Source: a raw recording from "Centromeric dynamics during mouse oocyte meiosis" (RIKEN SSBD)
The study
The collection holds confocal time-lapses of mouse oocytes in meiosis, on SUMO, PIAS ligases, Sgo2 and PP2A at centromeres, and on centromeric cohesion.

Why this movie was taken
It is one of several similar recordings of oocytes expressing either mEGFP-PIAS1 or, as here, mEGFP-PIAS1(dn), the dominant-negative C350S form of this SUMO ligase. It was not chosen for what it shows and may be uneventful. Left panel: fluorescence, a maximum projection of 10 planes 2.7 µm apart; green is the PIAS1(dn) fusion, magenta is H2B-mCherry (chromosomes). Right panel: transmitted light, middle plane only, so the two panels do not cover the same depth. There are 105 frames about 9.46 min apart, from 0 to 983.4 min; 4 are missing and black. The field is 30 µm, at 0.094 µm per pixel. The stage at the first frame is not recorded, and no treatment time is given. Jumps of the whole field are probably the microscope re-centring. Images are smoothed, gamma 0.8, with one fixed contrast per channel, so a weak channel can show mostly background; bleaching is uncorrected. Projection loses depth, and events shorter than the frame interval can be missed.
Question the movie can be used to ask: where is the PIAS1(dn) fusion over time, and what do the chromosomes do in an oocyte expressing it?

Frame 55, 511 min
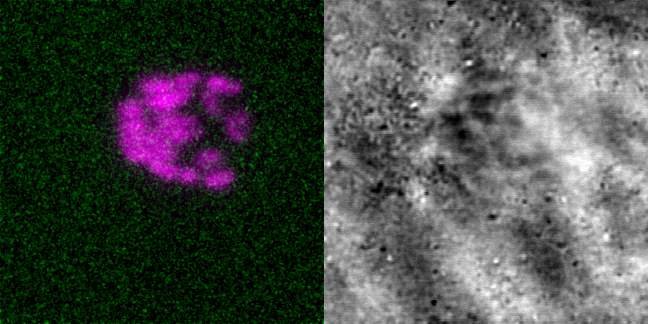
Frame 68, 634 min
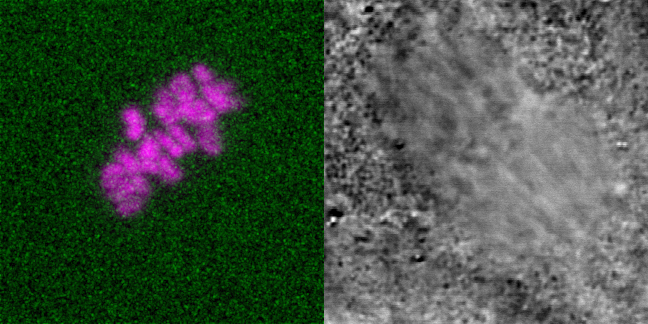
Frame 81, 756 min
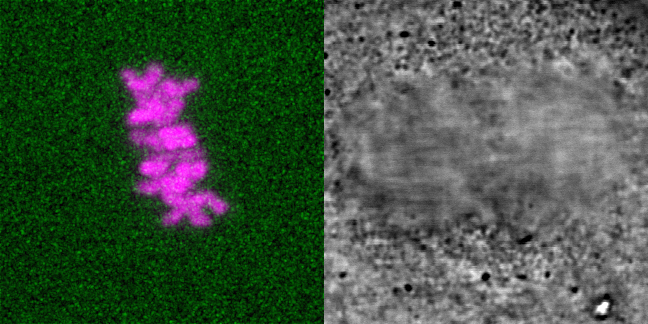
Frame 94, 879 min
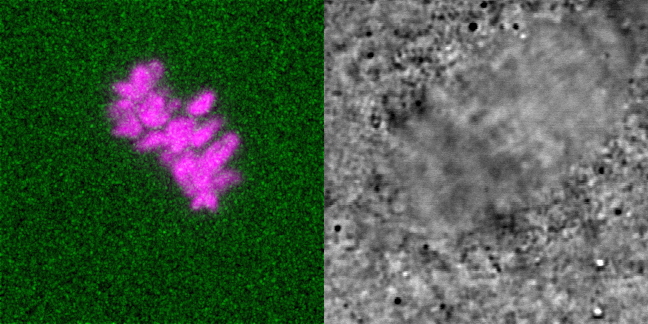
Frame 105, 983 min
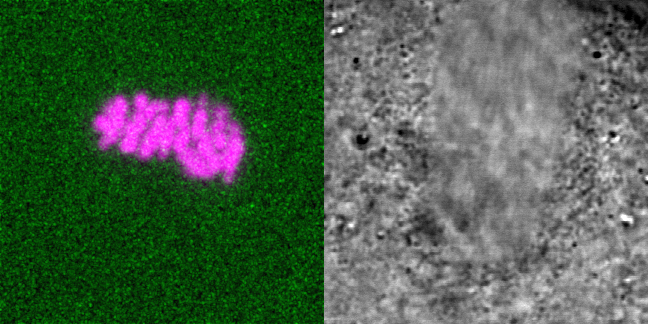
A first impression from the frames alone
The meiosis II spindle turns steadily in one direction, by more than a third of a turn, while arrested. The notes record separate swings. Across the sheets they add up to one sense of rotation. The plate leans about 30-35 degrees from horizontal at 615 min, stands upright near 728 min, leans the other way by 785-842 min and is almost horizontal again at 983 min, with the spindle zone staying perpendicular. By eye this is roughly 130-140 degrees in about 6 h with no clear reversal in the sampled frames. The meiosis I plate instead rocked back and forth (246-416 min). Possible causes are actin-driven streaming or cortical torque turning the spindle, or slow rolling of the oocyte about the optical axis. The movie cannot separate spindle rotation from whole-cell rotation because no fixed cell landmark stays in view.

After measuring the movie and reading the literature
Arrested egg spindle slowly turns about 130 degrees
While this mouse egg waited in metaphase of its second meiotic division, its spindle and chromosome plate turned slowly in one direction by about 130 degrees over 6 hours; 1 of 5 other eggs opened clearly did something similar, and nearby landmarks suggest, without proving it, that the spindle turned inside the cell.

What is missing comes first: in the main movie no fixed cell landmark is visible through the whole turn, bulk granule rotation could not be measured reliably, and no force was tested.

What is seen is firm. After the first division this oocyte builds a second spindle and stays in metaphase. Its chromosome plate turns counter-clockwise from 34° at 615 min to 166° at 983 min: +132°, 20.8° per hour, correlation with time 0.98. Eleven of 37 steps go back, by 13° at most, but every five-frame increment is forward. The granule-poor spindle zone in the single transmitted-light plane turns +139°, so the projection did not create the turn. In meiosis I the plate only rocked between 52° and 92°.

One of five other movies repeats it clearly. L29 turns +101° in the same direction, with one 29° reversal. L12 does not turn steadily. L11 is ambiguous, and L21 and L22 cannot be tested. So 2 of 3 readable meiosis II spindles turned. That is too few to speak of handedness or of an effect of PIAS1(dn).

Did the spindle turn within the cell, or the cell with it? In L29 an edge beside the spindle keeps its direction while the plate turns about 60°. In the main movie a granule cluster kept nearly the same bearing while the plate turned 38°, and shading outside the spindle fits a nearly fixed pattern better than a co-rotating one. These favour the spindle turning. Against this, granule registration in the main movie summed +58° for cytoplasm and +72° for the plate; it rests on few patches, but taken literally it favours the whole cell turning. A second cluster broke up and carries little weight. The L29 edge lies close to the field border and may not be cortex. I put spindle turning at about 60%, whole-cell turning at 23%, a mixture at 15%.

The mechanism is open. A spindle lying flat under the cortex could turn freely, but this is inference, and L29's edge, if cortex, argues against it there.

The source paper was not found, and the record is silent. The nearest paper opened, PMC8448345, describes metaphase II spindles held parallel to the cortex that rotate after activation. What remains as new is slow in-plane turning during arrest, in two oocytes, within a limited search of open papers. A wider field including the polar body, imaged every minute, would decide it.

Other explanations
1. Slow turning of the whole oocyte about the optical axis, about 23%. FOR: L20 registration sum +58° against +72°; L11's cortex tilts with its spindle. AGAINST: L29 edge fixed while the plate turns about 60°; L20 cluster A and outer shading.
2. Mixed: oocyte rolling plus spindle turning or tilting in depth, about 15%. FOR: outer pattern best at 0.25 of the spindle rate, changing plate thickness. AGAINST: plate and zone stay elongated and perpendicular, so most motion is in-plane.
3. Stage, camera, projection or field artefact, about 2%. AGAINST: cortex of L12 and L22 keeps its orientation in movies with the same timing; L20 and L29 steps are uncorrelated, 0.05; the single-plane zone agrees with the projected plate.
4. Effect of PIAS1(dn): not testable. Both clear cases are dn, n = 2; of two PIAS1 oocytes in meiosis II one does not turn and one is ambiguous. Shared handedness in two has a 50% chance at random.

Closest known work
Nearest, opened at search passages: PMC8448345. Metaphase II mouse spindle is held parallel to the cortex by actin and streaming; after activation it rotates from parallel to perpendicular, and with PLK1 inhibitor 10 of 35 spindles spin around the cell periphery. Same: mouse MII spindle, slow reorientation, flows as a possible driver. Differs: those turns follow activation; here no anaphase, over 6 h. What is left as new: a slow in-plane turn of over 100° during arrest, in 2 oocytes; the passages read do not measure in-plane azimuth in arrested eggs.
PMC5335560, opened at passages: whole eggs rotate counter-clockwise in IVF, driven by sperm. Same: sense, whole-egg rotation as a rival. Differs: far faster, needs sperm.
PMC4725770 (abstract only): actin centres the zygote spindle; different cell.
PMC3072972 (abstract only): Arp2/3 in mouse oocyte asymmetric division; no steady MII turn in the abstract.

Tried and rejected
Patch registration of granules: a 5° synthetic rotation was recovered as 5.04° from 226 patches, but real frames 9.46 min apart are too decorrelated for a firm rate. Outer granularity pattern turns with the spindle (coherence 0.81 at the spindle's rate) but the annulus still includes the spindle poles, so not used. Green channel as an oocyte outline: no consistent dark corner, no landmark. Cluster B down-weighted after checking its identity. Whole-image plate angles of L11, L12 and L21 are contaminated by polar body or stray chromosomes; zone angles and viewing used instead. Shared lab-frame cause: detrended angles of L20 and L29 correlate 0.26, steps 0.05. Shared handedness including L11: rejected, L11 is nearly round and its cortex moves.

